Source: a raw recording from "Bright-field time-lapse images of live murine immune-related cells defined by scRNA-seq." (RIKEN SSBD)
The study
The depositors filmed single live mouse cells in bright field, then isolated each with an automated cell picker and profiled it by single-cell RNA sequencing, which gave the cell its type. One set covers three cell lines (T cell, leukemia, hematopoietic progenitor); the other, which includes this file, covers primary peripheral blood mononuclear cells (CD4+ T, CD8+ T and B cells).

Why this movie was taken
It is one of many similar recordings, each pairing a cell's appearance over time with its sequencing-defined type; it was not chosen for any event and may be uneventful. It shows one primary CD4+ T cell. No treatment, stimulus or control is recorded; medium, temperature and substrate are unknown. Imaging is greyscale transmitted light, one focal plane, Nikon Ti2-E, 20x objective. There is no reporter: brightness is optical contrast and depends on focus. 30 frames, 1 min apart, 0 to 29 min; field 32 x 32 µm, enlarged 4x to 0.08 µm per pixel, so fine detail is interpolated. Contrast is fixed; no frames were dropped or averaged. The crop appears re-centred on the cell in each frame (inferred), so travel cannot be read, and neighbours or debris may shift because the crop moves. Any other cell in view is of unknown type.

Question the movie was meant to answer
What do the shape, outline and internal texture of this CD4+ T cell look like over 29 min, and do they change?

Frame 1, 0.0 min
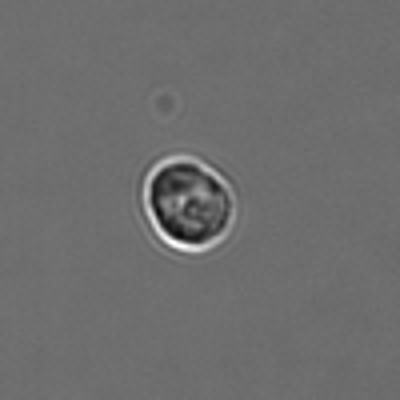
This CD4+ T cell is a primary mouse helper lymphocyte. In other work, resting cells of this type are mostly nucleus, with a thin shell of cytoplasm holding a few mitochondria and the centrosome. An actin cortex, pulled by myosin II and tethered to the membrane by ERM proteins, keeps them compact. When chemokine, adhesion or antigen-receptor signals arrive, that cortex loosens on one side, and the cell extends a leading edge and trails a uropod, or spreads on a surface. No stimulus is recorded here, so the recording asks what form the cell holds, and whether it changes, before sequencing identifies it.

At the start the cell is compact and apparently intact, about 7–8 µm across, the size of a small lymphocyte rather than an enlarged blast. Its smooth, continuous edge shows no blebs, lamellipodium or uropod, so the cortex appears to be under tension nearly all round. One flank is flattened with a shallow dent, a slight asymmetry that could be local cortical slackening, an indented nucleus beneath, or simply the cell's orientation. The mottled interior probably combines clumped chromatin with organelles, but without a label the nuclear border and a small ring-like feature near the centre cannot be assigned. One frame cannot show whether the cell is motile.

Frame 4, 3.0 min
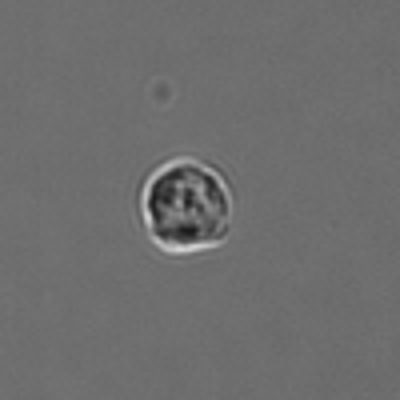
The CD4+ T cell changes its outline minute by minute, most likely because its cortex is being actively remodelled. By 1 min the flattened flank has straightened further or dipped slightly, and the opposite flank has straightened too, drawing the cell into a blunt wedge. By 2 min it has rounded up again, and by 3 min it is dome-shaped with a new flattened side. The wedge is gone within a minute, so it was either a reversible deformation or an irregular cell, perhaps with an indented nucleus, that turned its dented flank out of profile.

Myosin II contraction in one cortical patch and actin assembly in another would produce such reversible changes within a minute, though tumbling of a loosely attached, irregular cell could contribute. At 2 min a small, low-contrast corner appears beside the side that later flattens, and it is still there at 3 min. It is probably a thin protrusion, either an actin-driven flap or a small bleb. The internal mottling also rearranges in each frame, as expected if nucleus and organelles shift or turn, but focus changes could add to this. No stable front and rear has formed.

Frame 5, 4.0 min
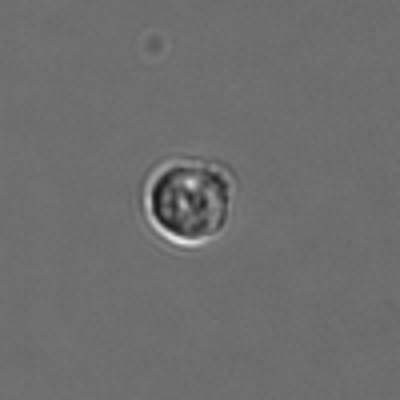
The CD4+ T cell has rounded up again, so the flattened side was another temporary shape and not the start of spreading or a lasting rear. Between 3 and 4 min that side bulges back into a smooth curve, and the thin corner beside it is no longer distinct. The corner was probably withdrawn as cortical tension evened out, although a turn of the cell could also hide it.

On the opposite side, a shallow notch now sets off a low, blunt bulge. Local membrane slackening or a small actin-driven push could make it, but the rim is faint there, so focus or tilt may exaggerate it. The cell's footprint is slightly smaller, which fits a rounder, taller cell better than a loss of volume.

The dark band inside the formerly flat side has dispersed and a bright spot has appeared near the notched side. Contents shifting or the whole cell rolling would both explain this. The deformation has changed sides without settling into a front.

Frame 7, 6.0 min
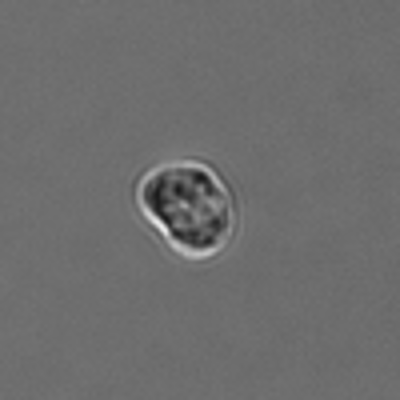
The CD4+ T cell first stays round, then elongates within a minute, so its compact form is still only temporary. At 5 min the bulge seen at 4 min has merged into a smooth curve, while a new notch sets off a small lobe on the adjoining side, where the rim is faint. By 6 min the cell is bean-shaped, roughly 8 by 6 µm, with one indented flank and the opposite flank partly flattened.

Myosin II tightening the cortex across the middle would probably squeeze the contents toward both ends, lengthening the cell without a volume change. Between the clearly focused outlines at 4 and 6 min the length rises from about 6.8 to 8.0 µm while the width falls from about 6.5 to 6.1 µm, which is close to what a stretch at constant volume requires. Alternatively, a bean-shaped cell viewed nearly end-on at 5 min has tipped onto its side; the blurred, faint rim then, and the reordered interior, allow this, and rolling could also hide and reveal a lasting dent. Both ends are blunt, with no distinct lamellipodium or uropod, so elongation alone does not show migratory polarity.

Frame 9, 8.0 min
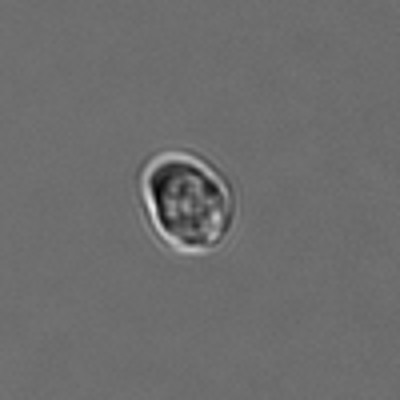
The CD4+ T cell pushes out a blunt lobe at one end and loses it within a minute, another attempt at asymmetry that does not hold. At 7 min the flank dent deepens, a shallower dip appears almost opposite, and beyond this waist the end turns pale and smooth, bounded by a dark band. The lobe is probably organelle-poor cytoplasm, with the bulky nucleus held behind the waist. Cortical myosin II could squeeze cytoplasm forward where the cortex is weaker, as in a broad bleb, or actin assembly could push it out. The deepening dent and new lobe favour active deformation over simple rolling of a fixed bean shape.

By 8 min the cell is a smooth oval with no waist, and its long axis has turned. The cortex probably drew the lobe back, although a turn could hide it. Bright granules now near the opposite end may be organelles that moved or came into focus. No stable leading edge or uropod has formed.

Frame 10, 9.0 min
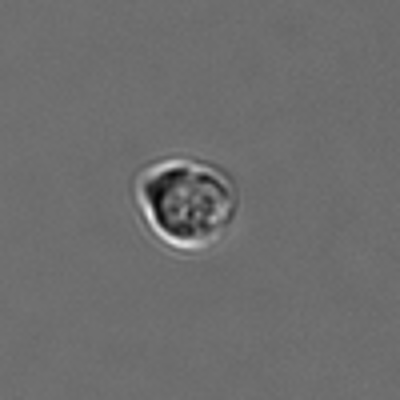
The CD4+ T cell shortens its oval into a rounder, teardrop-like form with one blunt corner, so its cortex is probably pulling unevenly again. The sides meeting at that corner have straightened, which probably means the cortex is tightening along them while cytoplasm stays in the angle between. A small actin-driven push at the corner would look the same. The dark zone inside the corner is wider, and a rounded, mottled body sits away from it. That body is probably the nucleus, and its dark spots could be the clumped heterochromatin typical of mouse nuclei, but organelles above or below it would also look mottled.

The bright granules stay on the side opposite the corner, as at 8 min. They are weak evidence against a roll, because the interior has been paler and the rim fainter toward that side in every frame so far, as uneven illumination or a steady tilt would make it, and the rest of the mottling has changed. Deformation and turning therefore both remain possible in this minute. The rim beside the granules is faint, so a thin edge there cannot be told from defocus. One frame does not make the corner a uropod or a front.

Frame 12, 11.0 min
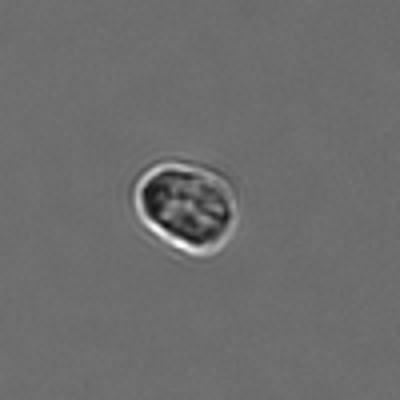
The CD4+ T cell broadens its corner into a blunt lobe, then absorbs it into an oblong body, so the corner was no lasting uropod or front. At 10 min a shallow dip on one flank sets off the lobe, whose interior is still dark and textured, unlike the pale lobe at 7 min. By 11 min the lobe has become one rounded end, and one long flank is nearly straight, with the opposite one slightly flattened. Cortical tension along both flanks probably draws the contents lengthwise; a cell turning to show a flatter side is also possible.

The rounded, mottled body seen at 9 min is no longer distinct, and pale streaks replace the granules near the opposite end. The nucleus has probably shifted or turned, but the rim is also more continuous now, so focus or tilt has changed too. That makes the faint edge at 9 min more likely optical than a thin protrusion. Elongation has recurred, still without a lamellipodium.

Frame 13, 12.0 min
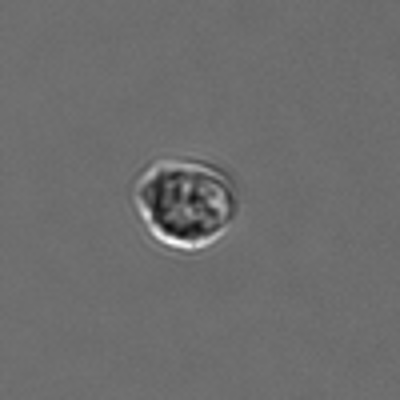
The CD4+ T cell rounds its main body while one end becomes a small angular cap, so it is again breaking symmetry at its edge. The long flank that was nearly straight at 11 min now curves outward, probably because cortical tension there has eased. At the end that was smoothly rounded and dark, a greyer, less textured wedge now lies beyond a dark band. The wedge is probably thin, organelle-poor cytoplasm, with the band marking the edge of the thicker body or nucleus.

Unlike the blunt lobe at 7 min, this cap has straight sides and corners. That fits an actin-supported flap or membrane held under tension better than a pressure-inflated bleb, which would be rounder. Pale material remains near the opposite end, but the interior has looked paler on that side since the start, so it says little about whether the cell rolled. The rim there has also faded, so tilt or defocus could contribute. The cap's corners stand out beyond the rounded body, so tilt alone is unlikely to have made it. Whether the cap becomes a leading edge depends on whether it persists.

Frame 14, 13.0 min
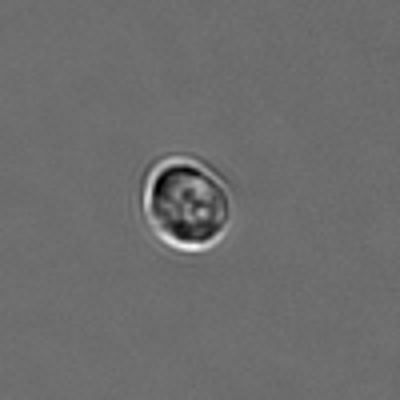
The CD4+ T cell loses its angular cap within a minute and returns to a compact, blunt oval, so the cap did not become a leading edge. It was visible only at 12 min, which limits its life to under two minutes. The cell probably withdrew it as its actin support was dismantled and cortical tension drew the membrane back over the cell body, although a turn could have hidden it.

A smooth, rounded edge with a broad dark band just inside now occupies that side. This fits a thicker, steeper margin replacing thin cytoplasm, though a focus change could also broaden the band. The adjoining flank, convex at 12 min, has straightened, so the asymmetry has moved rather than vanished; local cortical tightening or a tilt could cause that.

The pale patch near the opposite end has given way to a bright spot closer to the centre. The contents have been rearranged or reoriented, but the spot cannot be identified as a particular organelle.

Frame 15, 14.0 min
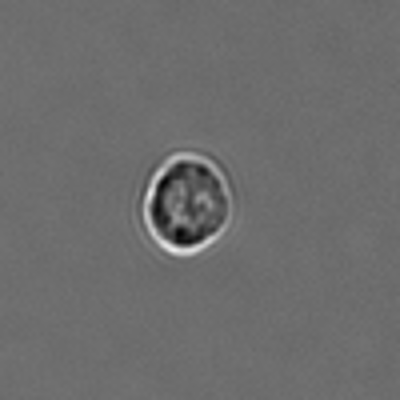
The CD4+ T cell evens out into a smooth, egg-shaped oval whose long axis has swung by about 40°, so the asymmetry of the last minute has again relaxed or turned instead of building into a front. The flank that was straight at 13 min now bulges outward. Cortical tension there may have eased, letting the contents push the membrane back out, but the internal mottling also fits best after a turn of about the same angle, so part of the change is probably the whole cell rotating in the plane. The sides near the two ends are only slightly straightened, with no lobe, cap or uropod.

The broad dark band left where the cap had been has narrowed and broken up, so it was probably not a lasting thick margin. Inside, the bright spot has given way to a pale arc, and a dark streak now separates two mottled pale areas. This could be chromatin and organelles seen from a new angle, but it does not show a divided nucleus. The outline is slightly larger, which fits mild flattening or a turn better than growth within a minute.

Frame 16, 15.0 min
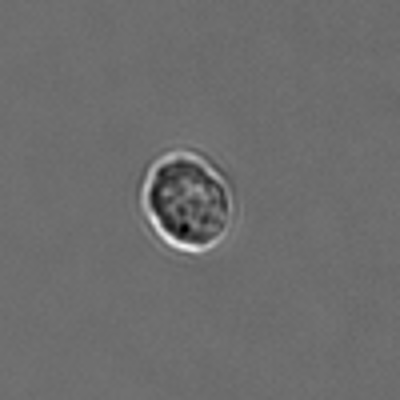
The CD4+ T cell draws in one flank and straightens the opposite one, so the even oval of 14 min lasted no longer than its earlier rounded forms. A shallow dent now interrupts a side that was convex, and the long axis has swung back by about 30°. Myosin II probably tightened the cortex at the dent, with the contents taking up the space on either side. The dent is too slight to make a waist, and neither end has become a lobe, cap or uropod.

A very dark spot near one end stays in almost the same place relative to the cell edge and becomes more compact. If it is the same structure, an organelle or a dense chromatin clump, the cell has not rolled far. However, one spot is thin evidence, because the mottling around it no longer matches. The dark streak and pale arc have broken up into finer mottling, so the streak was not a lasting partition; chromatin and organelles seen at a different angle or focus probably account for the change.

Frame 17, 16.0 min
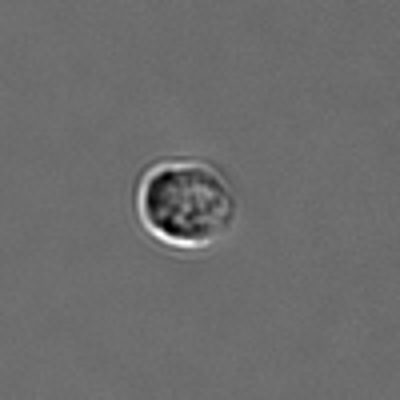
The CD4+ T cell gives up its tilted oval for a shorter, blunter form, with one broad, steep side and a paler, tapering end opposite. The flank dented at 15 min has filled out to a nearly straight slope, so the cortex there has probably relaxed, while the adjoining side that was a rounded end has flattened. Contraction has apparently shifted along the edge again.

At the tapering end the bright rim almost disappears, although it stays strong around the broad side. Cytoplasm may be thinning there into an actin-supported margin, with the thicker, darker contents held behind it. A tilt that takes this end out of focus would look similar, and the faint edge at 9 min did not last. It is therefore not yet a leading edge.

The compact dark spot is replaced by a broader clump closer to the broad side, and a second dark patch lies along that side. Contents have shifted or the cell has turned, so the spot can no longer be followed with confidence.

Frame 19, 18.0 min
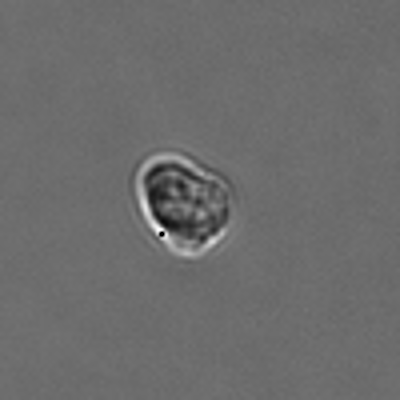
The CD4+ T cell rounds up, then elongates again within a minute with a pale cap at one end, so the tapering end of 16 min did not grow into a front. At 17 min the cell is nearly circular, and a smooth dark crescent borders its faint-rimmed side. The crescent could be a thin apron of cytoplasm beyond the thicker body, but a sloping edge or tilt would look the same.

By 18 min the crescent is gone and the cell is about 8.5 by 6.5 µm, with a dent in one flank. Cortical myosin II probably tightens there while cytoplasm gathers at the new cap, a pale zone beyond the dark, mottled body. The cap resembles the organelle-poor protrusions at 7 and 12 min, and its blunt edge does not distinguish actin-driven extension from blebbing. The contents are again reordered, so turning may contribute. The sharp black dot on the rim is probably a brightness-overflow artefact, not an organelle.

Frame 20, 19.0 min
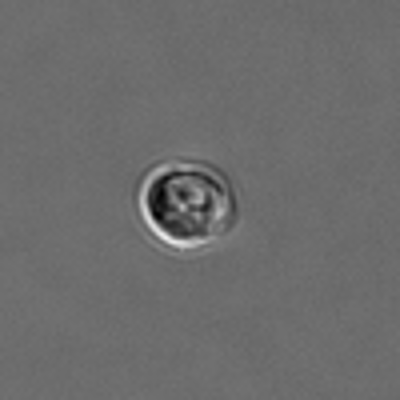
The CD4+ T cell draws in its pale cap and smooths out its flank dent within a minute, so the elongation at 18 min was another brief contraction and not the start of migration. The main body is nearly round again, probably because cortical tension has evened out. Part of the central mottling seems to keep its arrangement from 18 min with only a slight turn, so tipping of an elongated cell toward end-on is the less likely reading.

On the faint-rimmed side, a pale crescent with a smooth dark outer edge now lies beyond the mottled body, with a small rounded grey area at one end. A thin apron of cytoplasm, perhaps with a small bleb or membrane fold, would explain this. However, the rim has been weakest toward that side in every frame, including those with a plain rounded outline, and an edge lying above or below the focal plane also shows a dark border with a pale inner line. The crescents at 17 and 19 min are therefore not good evidence that the cell repeatedly extends membrane there.

Inside, a pale zone now surrounds a dark spot beside a bright one; this could be chromatin or organelles at a slightly different depth. The sharp black dot has vanished, supporting its reading as an artefact.

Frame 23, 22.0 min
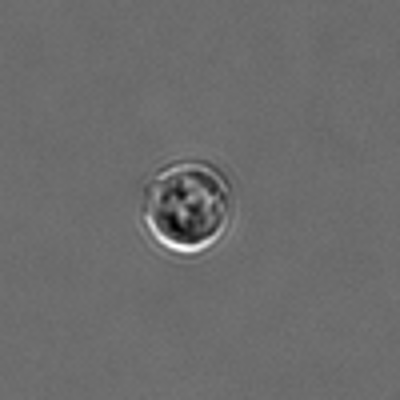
The CD4+ T cell keeps a thin-looking margin on one side until about 21 min, then becomes nearly circular, about 7 µm across, as a smaller irregularity appears on the opposite side. At 20 min the pale crescent seen at 19 min is still there, as a grey strip beyond the bright edge of the body. By 21 min it has narrowed to a small bump beside bright spots, and by 22 min that side is smooth. Thin cytoplasm drawn back over the body as its actin support is lost would narrow in steps like this. A tilted edge coming back toward focus would do so too, and the rim has been weak on this side all along.

At 22 min the rim opposite is interrupted by a pale, low bulge. The cortex may have weakened there, allowing a small bleb or actin-driven flap, though local defocus could also break the rim.

The central mottling seems to stay recognisable from 20 to 22 min if it turns in the plane by some tens of degrees, which argues against an end-over-end roll. The dark patch along the adjoining margin does not turn with it and always lies beside the brightest rim, so it is probably optical shading and not a landmark. No lasting front has formed.

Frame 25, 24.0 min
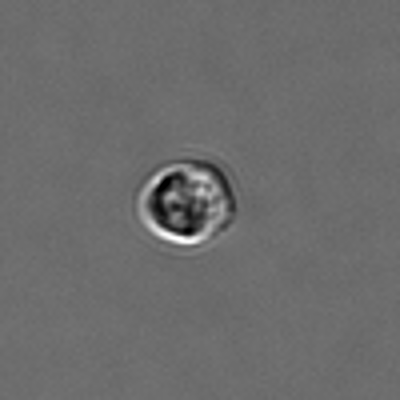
The CD4+ T cell rounds up almost completely, then extends a broad margin on one side, so the near-circular form was another pause. By 23 min the low bulge of 22 min is gone and the rim there is continuous. It was therefore a brief bleb or flap drawn back by the cortex, or local defocus. On the opposite side the rim is faint, and a dark curve sets off a pale pocket inside.

By 24 min that side carries a dark-edged apron, stepped off from the body at a small notch. The cell is about 1 µm wider along this axis and slightly narrower across it, with its dark, mottled body held toward the other end. The widening and the notch make a real change of outline likely. Actin assembly probably spreads cytoplasm there while the thick nucleus stays behind; the bright granules just inside could be organelles. The dark edge by itself does not show that the margin is thin, because other lymphocytes filmed in the same study show the same dark edge and bright inner line when they leave the focal plane, so this side may simply lie at a different height.

The apron lies on the side that looked thin at 20–21 min. That is also where the rim is always faintest, so the match does not establish a favoured side, and it is not yet a stable front.

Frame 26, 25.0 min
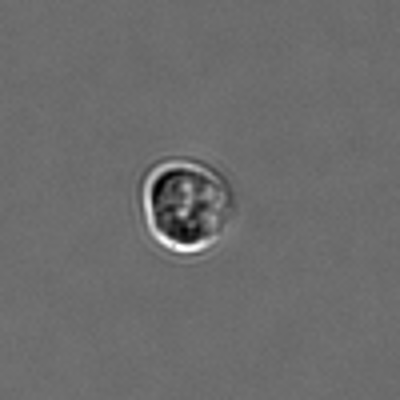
The CD4+ T cell draws most of its broad apron back within a minute, so this margin did not mature into a leading edge either. The cell narrows by roughly half a micrometre along the apron's axis and widens by a similar amount across it. This suggests that the cortex pulled cytoplasm back into the body and the contents spread sideways, although a turn would also change both widths.

Retraction looks uneven. The bright rim now continues around much of the former apron, but a gap remains, with a faint, low bump beside it. The bump is probably a remnant of thin cytoplasm or a small new flap, and local defocus could exaggerate it. The opposite flank has straightened and keeps a strong rim. Faint margins keep returning to this side, but the rim has been weakest toward it in every frame, whatever the outline, so they do not show a preferred side for protrusion. The lobe at 7 min and the cap at 12 min, which changed the outline itself, were on the other side of the field.

Dark, mottled contents now fill more of the footprint, and a pale curved streak replaces the bright granules. The nucleus and organelles may have moved into the space or turned.

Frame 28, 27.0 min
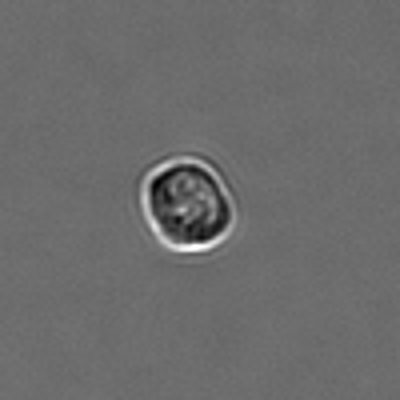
The CD4+ T cell keeps a thin-looking or sloping margin on the faint-rimmed side for one more minute, then shows a thick, steep edge there, so again no front has formed. At 26 min the low bump is gone, and a smooth, dark-edged strip with bright granules runs along most of that side. Thin cytoplasm may have spread along the edge again, or the side may be lying outside the focal plane.

By 27 min a bright rim surrounds the cell, with a dark band inside the formerly faint side. The cortex may have drawn the thin cytoplasm back into the body, although levelling of a tilted cell would restore the rim equally well. The outline is now a rounded polygon: one flank dips slightly beside a blunt corner, so cortical tension is probably still uneven.

A pale, mottled central region, framed by darker material, could be the nucleus with its chromatin clumps, but its border cannot be confirmed. The slightly larger footprint could reflect flattening or turning, and does not demonstrate growth.

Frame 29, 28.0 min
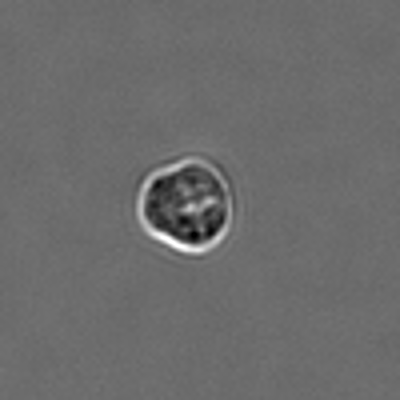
The CD4+ T cell shifts its contraction to the other side within a minute: the dip and blunt corner of 27 min smooth into a continuous curve, while two shallow dents appear opposite and set off a broad, blunt lobe. Myosin II has probably tightened the cortex at both dents, with the membrane between them bulging as contents are pushed into it.

The lobe is dark and finely mottled and has a strong, continuous rim. It therefore resembles the thick lobe at 10 min more than the pale caps at 7 and 18 min, and probably holds nucleus or organelle-rich cytoplasm, not a thin actin sheet.

A bright spot with a dark spot beside it, near the centre, keeps nearly the same place and arrangement. If these are the same structures, a large roll is unlikely and real deformation is favoured. Elsewhere the dark band at the margin breaks into finer mottling, so tilt or focus also contributes. The overall width is almost unchanged, which fits redistribution of contents without spreading.

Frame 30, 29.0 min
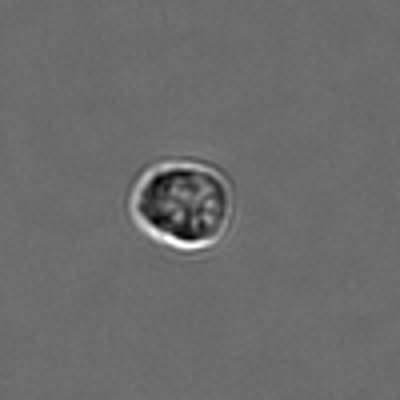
The CD4+ T cell absorbs its blunt lobe into an egg-shaped body: one of the two dents of 28 min fills out into a smooth curve, while the other remains as a nearly straight, slightly pinched flank. Cortical tension has probably eased at the first site but persists at the second. The cell lengthens slightly along the former lobe's axis and narrows across it, to about 8 by 7 µm, which fits redistributed contents or a modest turn.

The bright and dark spot pair is no longer recognisable. Pale patches separated by dark, branching streaks now lie within a darker margin, probably chromatin and organelles in a new arrangement or focus, not a segmented nucleus.

Over 29 min this cell keeps an intact edge and small-lymphocyte size while its shape changes repeatedly. Dents, lobes and thin margins mostly reverse within one or two minutes, without sustained spreading, a uropod or division. The cortex is probably active but not stably polarised; loose attachment and rolling may account for some changes, and migration cannot be judged from this crop.

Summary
A CD4+ T cell's shape reflects a balance between actin assembly, myosin II tension in the cortex and the bulky nucleus inside; these parts are known from other work and unlabelled here. In resting T cells the kinase LOK keeps ERM proteins phosphorylated (PMC4686857), and naive human T cells average about 209 µm³ against about 600 µm³ when activated (PMC10225623). This cell is about 6.5–9 µm long, which fits the unactivated size. It stays compact with an apparently intact membrane, yet repeatedly breaks and restores its symmetry. Shallow flank dents or flattenings come and go (0–1, 6–7, 15, 18 and 27–28 min), probably from local contraction. Blunt lobes or pale caps at 7, 10, 12 and 18 min are gone or absorbed a minute later. A thin-looking margin is seen at 19–21 min, returns as an apron at 24 min, partly withdraws at 25 min, and gives way to a steep edge by 27 min. Near-round forms at 17 and 22–23 min are only pauses, and the cell ends egg-shaped. No protrusion becomes a lasting front, and no uropod, sustained spreading or division appears.

Two findings support real deformation. Where the rim is complete, longer outlines are also narrower, so the estimated volume varies by only about 5%; a rolling bean should keep its width. Between 6 and 7 min the interior keeps its pattern while the lobe grows. In-plane turning, tilt and focus still contribute, as in the swing of about 40° from 13 to 14 min.

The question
The movie answers clearly for outline and only partly for texture. The cell is small, blunt and smooth-edged, and its outline changes within minutes: a dented oval at 0 and 15 min, longest at 7 min, a teardrop at 9 min, nearly circular at 22–23 min and egg-shaped at 29 min. The lobe at 7 min and cap at 12 min are the clearest brief asymmetries; the apron at 24 min widens the cell by about 1 µm but may partly reflect tilt. The interior stays mottled, but in most one-minute steps its pattern matches no better than frames far apart. Another CD4+ T cell in the study reshuffles its texture just as fast inside a nearly round outline, so texture change alone does not report deformation. There is no clear trend in size or form. A CD8+ T cell filmed in the same way shows an obvious uropod and thin lamellae, so such structures would have been visible here. One cell cannot show that these features typify CD4+ T cells.

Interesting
1. The cell makes protrusions that mostly fail within one or two minutes. Its cortex may be excitable but lack a cue, or adhesion, to stabilise a front. Confidence is moderate. Imaging an actin reporter every few seconds, with and without chemokine, ICAM-1 or myosin II inhibition, would test this.

2. Similar dented ovals at 0 and 15 min place the dent on the same flank, although the cell was reshaped in between. A recurrent contractile site or an indented nucleus returning to view could explain it. Confidence is low: the dents are very shallow and others lie elsewhere. Three-dimensional imaging of labelled nucleus and myosin would distinguish these.

3. Thin-looking margins favour one side, but this is probably not polarity. The strongest rim keeps nearly the same direction, and the interior stays paler toward the opposite side, in all 30 frames whatever the shape; the lobe at 7 min and cap at 12 min lie on the strong-rim side. Rounded cells in other recordings of the study also have a fixed shading direction. Uneven illumination or a steady tilt is the simplest cause. Focal stacks, a membrane label and rotating the dish would test it.

